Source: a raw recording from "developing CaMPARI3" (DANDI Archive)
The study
CaMPARI is a fluorescent calcium sensor that violet light converts permanently from green to red while calcium is high. It also dims reversibly when it binds calcium, the opposite sign to GCaMP. To develop CaMPARI3, the authors expressed CaMPARI1 and candidate variants in mice with viral vectors and compared them in living visual cortex.

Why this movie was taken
It is one of many recordings made to compare variants. Here variant 17 was delivered by retro-orbital PHP.N virus to mouse phpV17-2 (age P60, sex not recorded). Two-photon imaging at 950 nm, 140 µm deep by the recording's name, during visual stimulation of unstored type and timing. Left: fluorescence (calcium rise = darker). Right: same area, fall below each pixel's 85th percentile in the clip, in noise units (1 black, 16 white), so dimming looks white. The clip covers 0 to 59.6 s: 150 frames, 0.4 s apart, each averaging 12 raw frames (1-1800 of 9640). It is a 172x172 px crop of a 512x512 field, enlarged 2-fold and smoothed; crop and excerpt were chosen using the authors' traces, so not random. Scale not recorded. Motion and bleaching are uncorrected; noise, movement, bleaching, stray light or vessel shadows can also change the picture. Structures are not labelled.

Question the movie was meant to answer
Does this variant's fluorescence change during visual stimulation and, if so, where and when?

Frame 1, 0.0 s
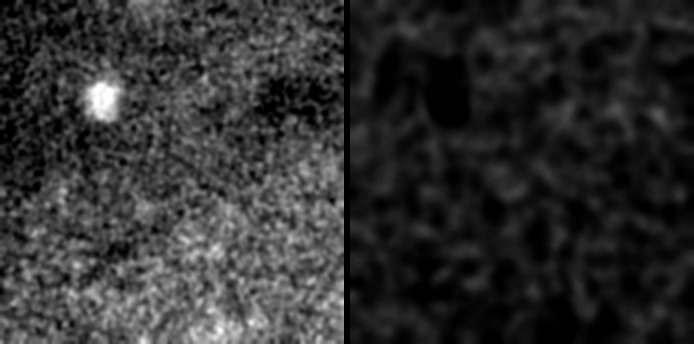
The bright compact body is most likely the soma of a layer 2/3 neuron in mouse visual cortex, given the 140 µm depth and the PHP.N capsid, which in other work favours neurons. It stands far above its surroundings, so it probably carries much more variant 17 than its neighbours. The fainter, grainy signal around it is probably neuropil, the mesh of dendrites and axons, and the darker patches may be vessels or weakly labelled tissue.

When visual input makes such a neuron spike, voltage-gated channels admit calcium, which binds the sensor and dims it. Pumps and exchangers then clear the calcium, and fluorescence should recover. Spikes are therefore expected to appear as darkening, and the experiment asks whether this variant reports them in living cortex. Violet conversion to red is a separate, permanent reaction that is not being followed here.

At this moment the soma appears to be at rest: it is bright, part of it at the display's upper limit, and the dimming map is black over it, placing it near its own upper fluorescence level. That fits low calcium. The neuropil instead lies a few noise units below its own upper level almost everywhere. Because that level is set from the whole clip, a diffuse signal like this means only that the tissue is below its brightest; it is not a calcium rise, and no other cell stands out from it.

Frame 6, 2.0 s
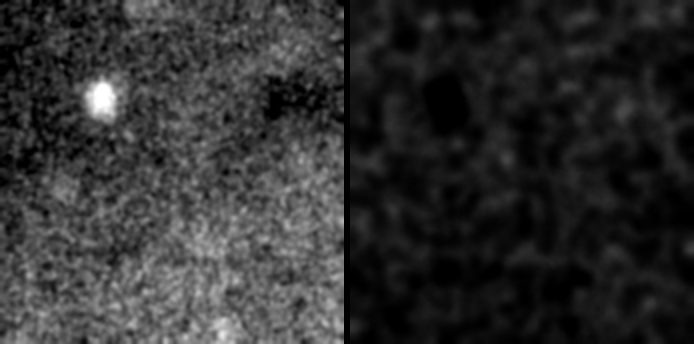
The bright neuron stays at rest through these two seconds. Its soma holds its brightness in every frame and the dimming map stays black over it, so variant 17 there remains mostly calcium-free, with no sign of a burst large enough to darken it. One or two spikes could still go unseen if the calcium they admit is cleared quickly or binds too little sensor, and because the brightest part of the soma is at the display limit. Because stimulus timing is unknown, this could be a gap between stimuli, or a stimulus this cell does not prefer.

The neuropil is just as steady, so there is no shared calcium change either. A fainter rounded patch below the bright soma, probably a weakly expressing or slightly out-of-focus cell, and the dark cleft in the lower neuropil vary only about as much as noise. The tissue therefore gives no clear sign of a focus shift.

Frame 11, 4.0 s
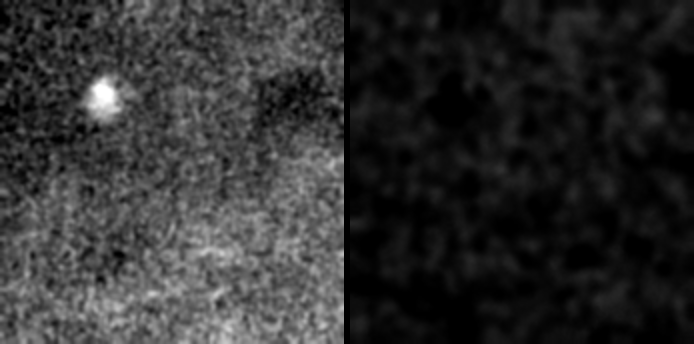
The bright neuron still shows no sign of a calcium load. Its soma stays far above the neuropil, keeps its size and shape, and the dimming map stays essentially black over it, so variant 17 there is probably still mostly calcium-free. It also stays in place, so there is no sign that brain movement has carried it sideways.

The neuropil brightens very slightly across the field, peaking near 3.6 s, and the map darkens with it. For this sensor that is opposite in sign to a calcium rise, so it may be a small fall in resting calcium or a change in light or depth. The faint rounded patch below the soma looks weaker by 4.0 s and the lower cleft is shallower, but both changes are about as large as the noise, so they are not good evidence for either calcium or a depth change. There is still no convincing visual response.

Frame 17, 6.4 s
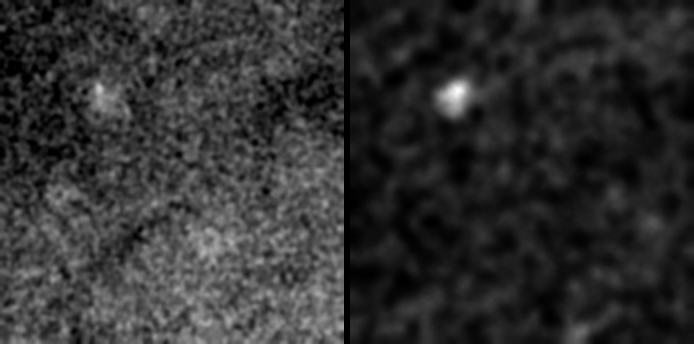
The bright neuron now shows the movie's first strong candidate calcium response. Its soma begins to dim at about 4.4 s, falls fastest near 4.8 s and by 6.4 s has lost about 60% of its brightness above the neuropil, when the map is near white over it. If this is calcium, the cell probably fired a sustained train, with entry outpacing clearance so that more and more variant 17 became calcium-bound. A build-up over about 2 s fits repeated spiking or slow sensor binding better than a single spike.

The neuropil dims too, starting at the same moment and reaching its lowest level by 5.2 s, though far less than the soma. The loss is greatest in the brightest neuropil and small in the dark patch level with the soma, probably a vessel, so fluorescence itself is falling more than stray light is changing. Other work on mouse visual cortex finds that moving gratings drive neuropil calcium more reliably than neighbouring cells [PMC5519560], so a shared visual input to many fine processes plus strong firing in this one neuron is a natural reading. A brief change in laser power or depth could produce the small shared part, but not easily the much deeper loss confined to the soma. The soma barely moves sideways, and neither the lower cleft nor the faint patch below it changes beyond noise.

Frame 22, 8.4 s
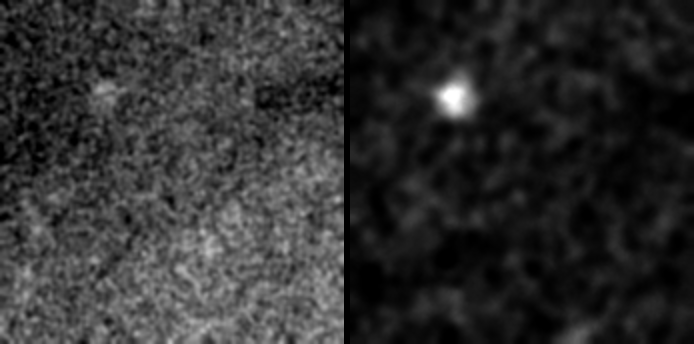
The bright neuron has gone from building up its candidate calcium load to holding it. Its soma dims further until about 7.6 s, by then having lost about 70% of its brightness above the neuropil, and stays flat to 8.4 s with no recovery. The map's white area spreads into a rounder spot, as expected if variant 17 is calcium-bound throughout the soma; its centre reaches the display limit, so small further changes could be hidden there. A plateau this long probably means continued firing that balances calcium clearance, or slow release of calcium by the sensor.

The neuropil does the opposite: it brightens steadily back toward its level before the event while the soma stays dim. A shared change in laser power would have returned both together, so this separation supports calcium in the soma, whose load outlasts the brief neuropil dip. The faint rounded patch and the lower cleft vary only about as much as noise, which neither supports nor excludes a small change in depth.

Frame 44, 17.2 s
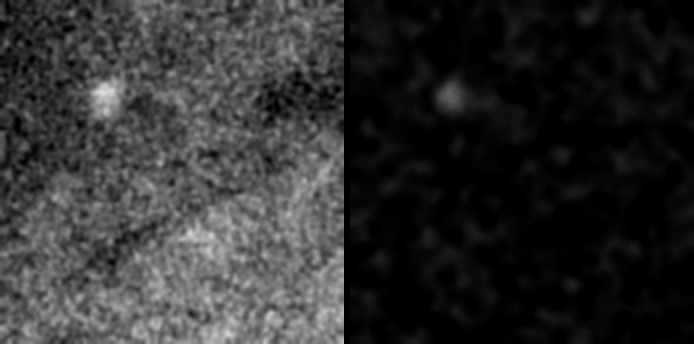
The bright neuron only half clears its first candidate calcium load before taking on a second. Firing probably slowed from about 9.2 s, letting pumps and exchangers gain ground and variant 17 release calcium, so the soma brightens until 11.6 s. By then it has regained only about half of the lost brightness and the map is still grey over it. Reversal at the same place rules out bleaching or permanent conversion as the main cause of the dimming.

The soma then dims again from about 12 s, is darkest near 13.6 s and stays partly dim to 16 s, recovering slowly by 17.2 s. This second load is smaller than the first and begins with sensor still bound from it, as expected if a new burst of spikes arrived before clearance was complete. The neuropil dims at the same time, about 8 s after its first dip, but by much less than the soma, so shared light or focus cannot account for most of the somatic change.

The onsets near 4.4 and 12 s are about 8 s apart, which raises the possibility of a repeated stimulus. Two events are too few to establish a rhythm.

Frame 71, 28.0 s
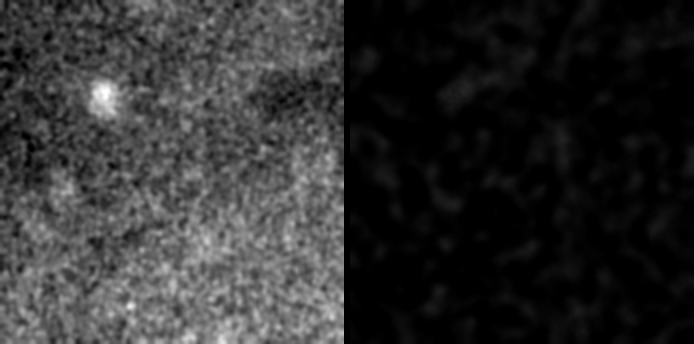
The bright neuron keeps clearing its second candidate calcium load until 19.6 s, then takes on a third. At 19.6 s its soma has regained roughly 80% of its starting brightness above the neuropil. It starts to dim just after 20 s, falls fastest near 20.4 s, is darkest at 22.4 s and recovers slowly, halfway by 26.0 s and close to its previous peak by 27.6 s. A loss of about half its brightness above neuropil, building over some 2 s and lasting about 6 s, again fits a train of spikes followed by slow clearance or slow release by the sensor. It is less deep than the first load, so fewer spikes may have bound less of variant 17.

The neuropil dims together with the soma at 20.4 s, nearly as much as in its first dip, so it too follows an interval of roughly 8 s between events. It has regained its earlier level by about 25 s, while the soma still has some way to go. Repeated recovery supports reversible calcium binding, and the much larger loss in the soma is not explained by the shared dip. At 28.0 s both soma and neuropil are starting to fall again.

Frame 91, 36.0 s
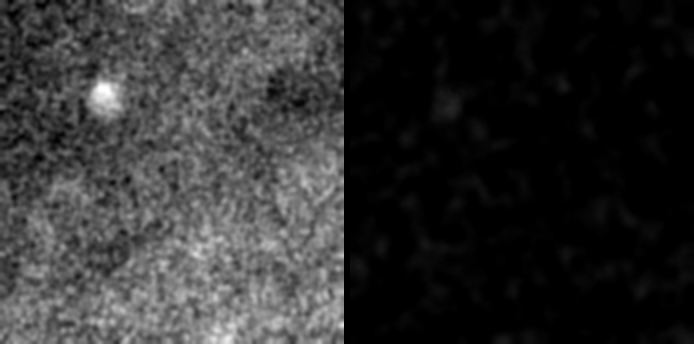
The bright neuron takes on a fourth candidate calcium load and largely clears it within about 7 s, probably after another burst of spikes. Its soma starts to dim at 28.0 s, falls fastest near 28.4 s, has lost about half its brightness above the neuropil by 29.2 s and stays dim to about 31.2 s. It is half recovered by 32.8 s and close to its earlier peak by 35.6 s. Loading in little more than a second followed by recovery over 3 to 4 s fits fast calcium entry and slower clearance and release from variant 17. Repeated recovery again argues against bleaching or conversion.

The neuropil dims at the same onset but reaches its low by about 29 s and is largely back by 30.4 to 31 s, while the soma is still near its darkest. A change in light or laser power affecting both could not leave the soma dark alone, so this delay supports a longer-lasting load in the cell than in the surrounding processes.

The four loads begin near 4.4, 12, 20 and 28 s, a spacing close to 8 s shared by soma and neuropil. This points to a repeating stimulus, or less likely an internal rhythm, but needs the stimulus record. No other cell stands out from the shared neuropil signal. At 36.0 s the soma and neuropil are beginning to fall once more.

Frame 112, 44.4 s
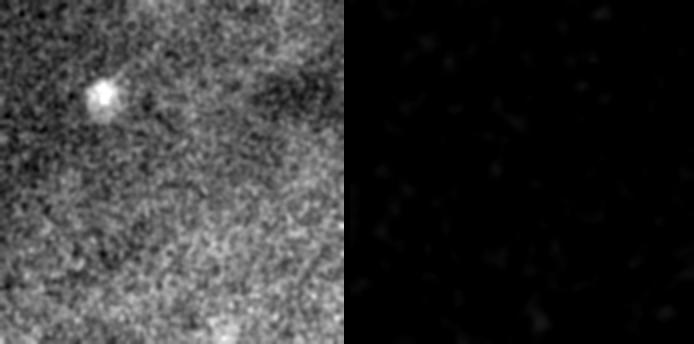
The bright neuron takes on a fifth candidate calcium load and clears it, probably after another train of spikes. Its soma starts to dim at 36.0 s, has lost about half its brightness above the neuropil by 38.0 s and stays dim to 40.4 s. It is half recovered by about 41.6 s and bright by 43.2 to 44.4 s, when the map is black over it. Variant 17 there therefore still returns to its bright, calcium-free state, with no obvious loss to bleaching.

The onset falls where the roughly 8 s spacing predicted, for the fifth time, which strengthens the case for a repeating stimulus. An internal rhythm or periodic movement could also recur, so the stimulus record is still needed.

The neuropil dims from 36.0 to 38.0 s about as strongly as in the earlier cycles and then climbs above its previous level, so its response is shared and repeated while the soma's is several times deeper. The dark, probably vascular, patch changes less than the bright neuropil, which favours a real loss of fluorescence over stray light. By 44.4 s the neuropil is already starting to dim again, while the soma is still bright.

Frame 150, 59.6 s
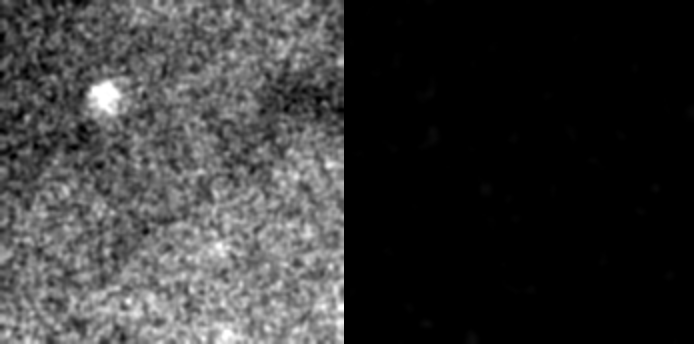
The bright neuron responds only weakly for the rest of the clip, although the roughly 8 s rhythm in the tissue goes on. The neuropil dims from about 44.4 and 52.4 s, on schedule and nearly as strongly as in most earlier cycles. The soma dips a little after each, lowest near 46.4 s and 54.0 s, losing about 17% and 27% of its brightness above the neuropil against about half in the three loads before. These dips exceed the local neuropil change, so a few spikes are likely, but far less of variant 17 binds calcium.

Such a split fits a repeating stimulus that keeps driving many fine processes while this cell fires strongly to only some versions of it, or adapts. Work with the parent sensor, also imaged at 950 nm, alternated gratings drifting in eight directions for 4 s with grey for 4 or 8 s [PMC9871923]; a 4 s grating and 4 s grey would give this 8 s cycle, but nothing in the movie shows that this protocol was used here.

The soma ends about as bright as it began, so there is no lasting loss of variant 17 signal, although the neuropil around it has become brighter. Across the clip the cell shows probable reversible calcium loads; naming the visual stimulus needs its record.

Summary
The bright cell is probably a layer 2/3 neuron. In such a cell, spikes admit calcium, the calcium binds variant 17 and dims it, and pumps then clear the calcium so the sensor brightens again.

The soma rests until about 4.4 s, then takes on five candidate calcium loads, starting near 4.4, 12, 20, 28 and 36 s. The first removes about 70% of its brightness above the neuropil and reaches the map's display limit. The second starts before the first has cleared and is smaller; the next three each remove about half. The soma stays dim for about 4 to 6 s each time. Two weak dips follow, lowest near 46.4 and 54.0 s.

The neuropil dims in all seven cycles, from near 4, 12, 20, 28, 36, 44 and 52 s, much less than the soma in the strong bouts, and usually starts to recover first. It loses most where it is brightest and least in a dark, probably vascular patch. This favours calcium in many fine processes over stray light, although small changes in laser power or depth are not excluded. Recovery argues against bleaching or permanent conversion as the cause.

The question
Yes: variant 17's fluorescence changes during the stimulation period, strongly in one soma and weakly across the neuropil. The timing strongly suggests a periodic stimulus. Dimming recurs every 8 s here, and in three other recordings of this variant, from this mouse and another, it falls at the same phase of an 8 s cycle counted from the start of each recording. Clips of variants 7 and 10 show no clear 8 s rhythm. A rhythm locked to the start of recording is hard to explain by breathing or spontaneous activity. An earlier study of the parent sensor used gratings in eight directions for 4 s with 4 or 8 s of grey [PMC9871923], and the shorter version would give 8 s. The stimulus record for this movie is still missing, so vision is the likely cause but not proven, and no direction can be assigned. One cell in an excerpt chosen for its traces cannot show how commonly cells respond.

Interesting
1. The neuron responds strongly in five cycles and only weakly in the next two, while the neuropil keeps dimming. It may prefer certain stimuli in the sequence, or adapt; neuropil in other work is more reliable than neighbouring cells [PMC5519560]. I am sure of the split but unsure of the cause. Aligning repeated, shuffled directions with the traces would separate these.

2. The soma stays dim for several seconds, often after the neuropil has begun to recover. The neuron may fire throughout a prolonged stimulus, or slow calcium release by the sensor may stretch a shorter burst. The duration is clear; small double peaks within bouts are not resolved from noise. Electrical recording from the same cell, with faster imaging, would test this.

3. The neuropil brightens slowly through the clip, underneath its repeated dips, and so the map fades to almost black. This is the reverse of bleaching. Light-driven brightening of the sensor, a slow fall in calcium, or a drift in laser power or depth could each do this. Confidence in the cause is low. Imaging at several laser powers without stimulation, with motion correction and a calcium-insensitive marker, would help.

